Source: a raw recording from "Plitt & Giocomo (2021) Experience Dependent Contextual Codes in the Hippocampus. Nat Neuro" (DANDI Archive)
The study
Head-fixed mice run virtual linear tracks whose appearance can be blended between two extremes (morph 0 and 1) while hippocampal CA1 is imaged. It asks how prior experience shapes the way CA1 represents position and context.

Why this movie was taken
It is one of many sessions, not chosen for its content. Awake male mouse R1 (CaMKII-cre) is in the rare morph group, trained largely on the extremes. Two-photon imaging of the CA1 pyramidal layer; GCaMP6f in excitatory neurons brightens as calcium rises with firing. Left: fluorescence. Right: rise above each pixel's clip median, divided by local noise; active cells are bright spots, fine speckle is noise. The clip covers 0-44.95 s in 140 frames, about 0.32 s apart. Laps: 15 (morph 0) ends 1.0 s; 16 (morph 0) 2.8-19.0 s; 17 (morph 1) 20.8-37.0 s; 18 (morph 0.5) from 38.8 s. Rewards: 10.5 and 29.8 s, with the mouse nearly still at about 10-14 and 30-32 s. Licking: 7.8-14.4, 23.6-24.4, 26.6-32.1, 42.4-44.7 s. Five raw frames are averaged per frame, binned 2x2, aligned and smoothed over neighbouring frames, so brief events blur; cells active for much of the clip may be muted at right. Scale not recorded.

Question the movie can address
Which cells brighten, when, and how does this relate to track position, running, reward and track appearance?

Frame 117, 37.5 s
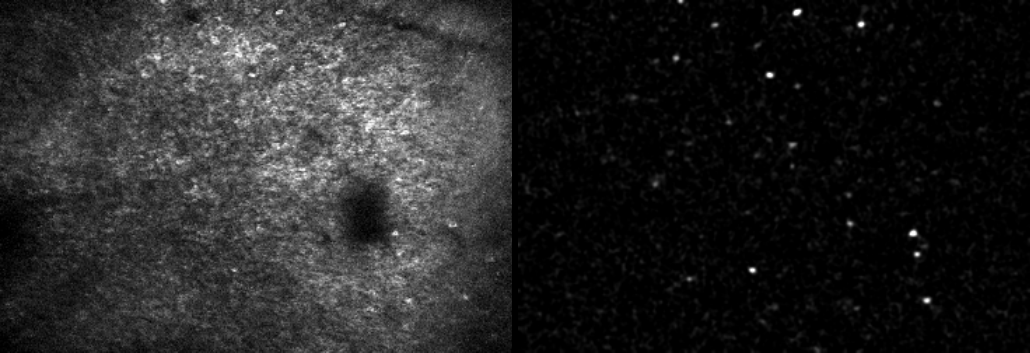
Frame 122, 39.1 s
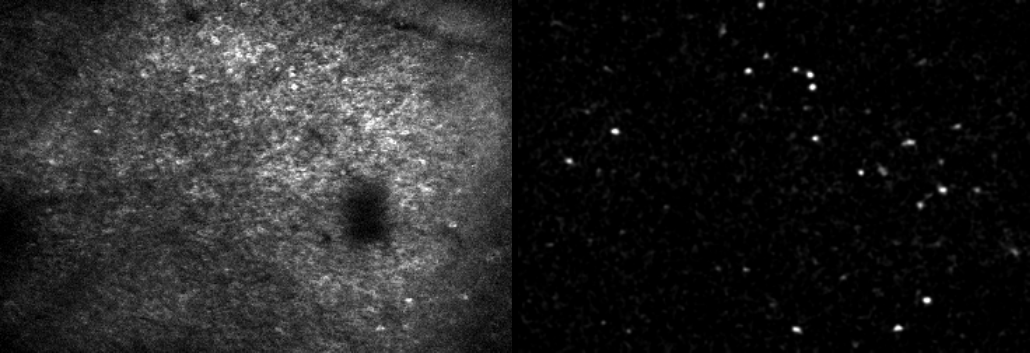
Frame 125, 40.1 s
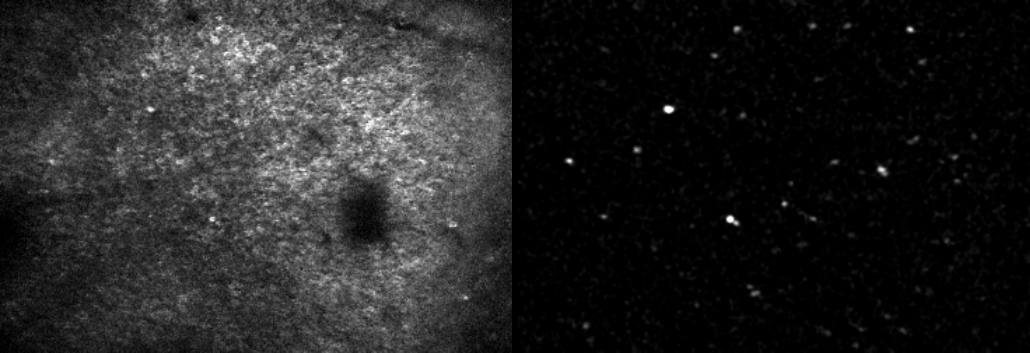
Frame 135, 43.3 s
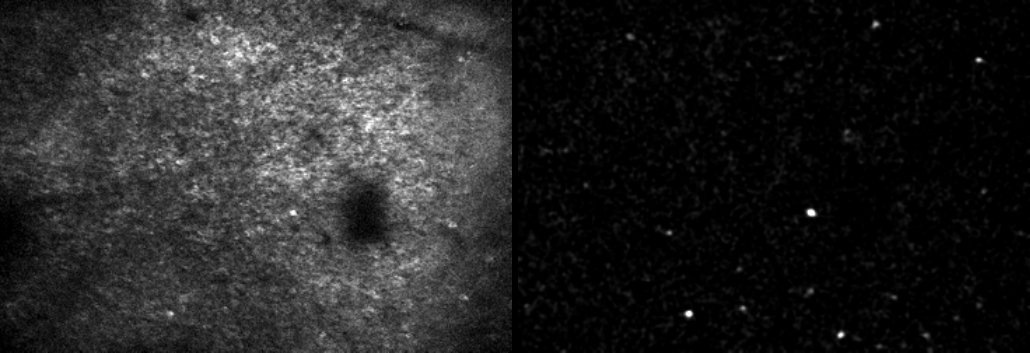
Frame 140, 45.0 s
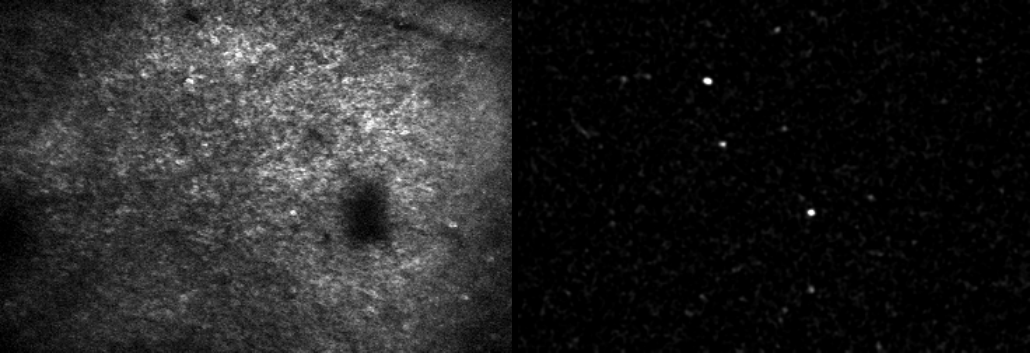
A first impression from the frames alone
The ambiguous blend recruits mostly the morph 1 map. Frames: many cells lit at 39.1-40.1 s also fired at matching positions on lap 17, and almost none did on lap 16. The earlier analysis gave a population correlation of 0.47 with lap 17 and 0.04 with lap 16. Knowledge: attractor-like CA3 input could complete an ambiguous scene toward one stored map. Inference: training on extremes leaves two maps, and this blend falls mostly on one. Simple carry-over is less likely because consecutive laps 16 and 17 share almost nothing. It is one blend lap, cut off near 200 cm, and another rare-morph mouse's blend lap reportedly matched neither map.

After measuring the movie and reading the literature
One half-blended lap matched one familiar track
On one lap of a virtual track halfway between two familiar ones, a mouse's hippocampal cells followed the sequence of the familiar track it had just run about as closely as repeat laps of one track match each other, but a single lap cannot show why that track was chosen.

Limits first: the claim that this blend recruits the morph 1 map in general needs other blend laps, held-out laps of both extremes, and blends that follow morph 0. None is in the clip. A held-out test using the mouse's other session failed its own positive control over the relevant stretch. What follows concerns one lap in one mouse.

CA1 place cells fire in sequence along a track, and different tracks can evoke different sequences. This mouse, trained mainly on two extreme virtual tracks, ran one lap of each (16 = morph 0, 17 = morph 1), then 190 cm of a half-blend (lap 18).

The observation is real. Activity on lap 18 correlates 0.51 with lap 17 and about 0 with lap 16; laps 16 and 17 share almost nothing. It survives background subtraction, a pixelwise test and choosing cells without lap 18, and does not rest on a few bright cells. Of 49 spots active only on lap 17, 28 recurred; of 41 active only on lap 16, 3 did, no more than expected from unrelated spots. Averaging and smoothing span about a second and cannot link laps 18 s apart.

Four pairs of same-track laps in another mouse correlate 0.44-0.65, so lap 18 looks like a repeat of morph 1, with half its active spots unmatched, as in ordinary lap-to-lap turnover. Some measurements are weaker: fidelity falls from 0.63 to 0.36 after 100 cm, dips near 150 cm, and the strictest threshold gives only p = 0.045. The first 20 cm carry a small signal common to all three laps; removing it changes nothing.

Why morph 1 was chosen is untested. Whole-map selection between two stored maps is the natural reading, and models with orthogonal memories predict it, but they also predict hysteresis, and lap 17 was morph 1. The reader's case against carry-over is weak, since an unambiguous cue can reset a map that a blend leaves alone. Gap activity differed with the preceding context, yet barely resembled the start of lap 18, and R2's 0.5 lap, also after morph 1, did not match it. Stimulus jitter or perceptual asymmetry remain open.

The result is ordinary for the field. Intermediates falling coherently on one of two fully remapped maps are known. The source could not be opened; from memory, discrete remapping in rare-morph mice is its main result. What is left is a single-lap example.

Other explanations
1. Carry-over from the preceding morph 1 lap: 0.4 as a substantial contributor. For: lap 17 was morph 1; hysteresis is expected with orthogonal memories (PMC4046921); gap activity was alike after two morph 0 laps (0.64) and unlike after the morph 1 lap (0.08-0.13) (3 gaps). Against: lap 17 did not inherit lap 16's map, but an unambiguous cue could reset it; R2's 0.5 lap also followed morph 1 and did not match it (1 lap, after a 10.7 s gap); the 17-18 gap itself barely resembles the lap 18 start (0.14), and the 16-17 gap resembles the lap 17 start as much (0.17).
2. This blend simply looks closer to morph 1, or trial jitter put it there, with no attractor: 0.3 as a contributor. Values are nominal; untestable here.
3. Shared speed, elapsed time or start-of-track cells: under 0.05. Over 0-90 cm, with similar speeds by the record, 16-18 is 0.02 and 17-18 is 0.63; removing the first 20 cm changes nothing. Speed after 100 cm was more alike on laps 17 and 18 and is not separately controlled.
4. Processing: under 0.03. The 5-frame averaging and 1-2-1 smoothing span about 1 s and cannot link laps 18 s apart; a clip-median baseline would mute cells active on both, not create matches; the left panel gives the same values. Drift or adjacency would also link laps 16 and 17, which share nothing. Excerpting does matter: it leaves a single blend lap, cut at 190 cm, with its pairing set by clip choice.
5. Lap 16 an unusual morph 0 lap: 0.1. Laps 15 and 16 agree at track end (0.79). Beyond 200 cm lap 16 matches R1's other-session morph 0 lap (0.10, p = 0.002) and not 47(1) (0.00); lap 17 the converse (0.14 and -0.03). Against: lap 16 also gave 0.20 (p = 0.008) with the few end bins of morph 1 lap 45, and its first 180 cm have no same-track check.

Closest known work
Nearest opened: PMC7282808 (Sanders 2020). It summarises square-circle morph studies: where extremes remap completely, intermediates switch coherently to one map, and it predicts such assignment grows with training. Same: unrelated extremes, coherent assignment. Differs: theory and review of rat open-field data. Left as new: only a single-lap VR example, hence nothing general.
PMC4046921 (opened): CA3 model; orthogonal memories give abrupt coherent transitions and hysteresis. Same: proposed mechanism and the carry-over rival. Differs: a model.
PMC9065029 (opened): mouse CA1 geometric morphs, sigmoidal, attractor-like population change. Differs: freely moving, 20-min sessions, partly correlated maps.
PMC10120768 (passages opened): pattern completion and remapping in retrosplenial cortex and CA1 on VR tracks. Differs: visual variability and altered tracks.
PMC13092332 (passages opened): cites the source on remapping; no morph test found.
PMC8893323 (source), PMC2680068 (Wills 2005), PMC2904215 (Colgin 2010): tried, not available.

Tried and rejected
Cross-session templates: R1's other session registers well (peak 0.59); a rigid match gave no signal even for same-track pairs; local registration recovered mostly same-track signal, beyond 200 cm only, and at 0-180 cm lap 18 gave 0.024 with 47(1) and -0.018 with 46(0), neither significant, with same-track controls failing too. R2 cross-session: a rigid-match hint of 0.10-0.13 for lap 75 with old morph 1 laps was absent in the left panel and not significant after local registration (0.06-0.09, p = 0.06-0.08). Blend-specific cells: 33 of 66 lap 18 spots were on neither earlier lap, but same-track pairs leave about as many unmatched. A few bright cells driving the result: rejected. The reader's remark that R2's blend matched neither map: that clip contains no morph 0 lap.

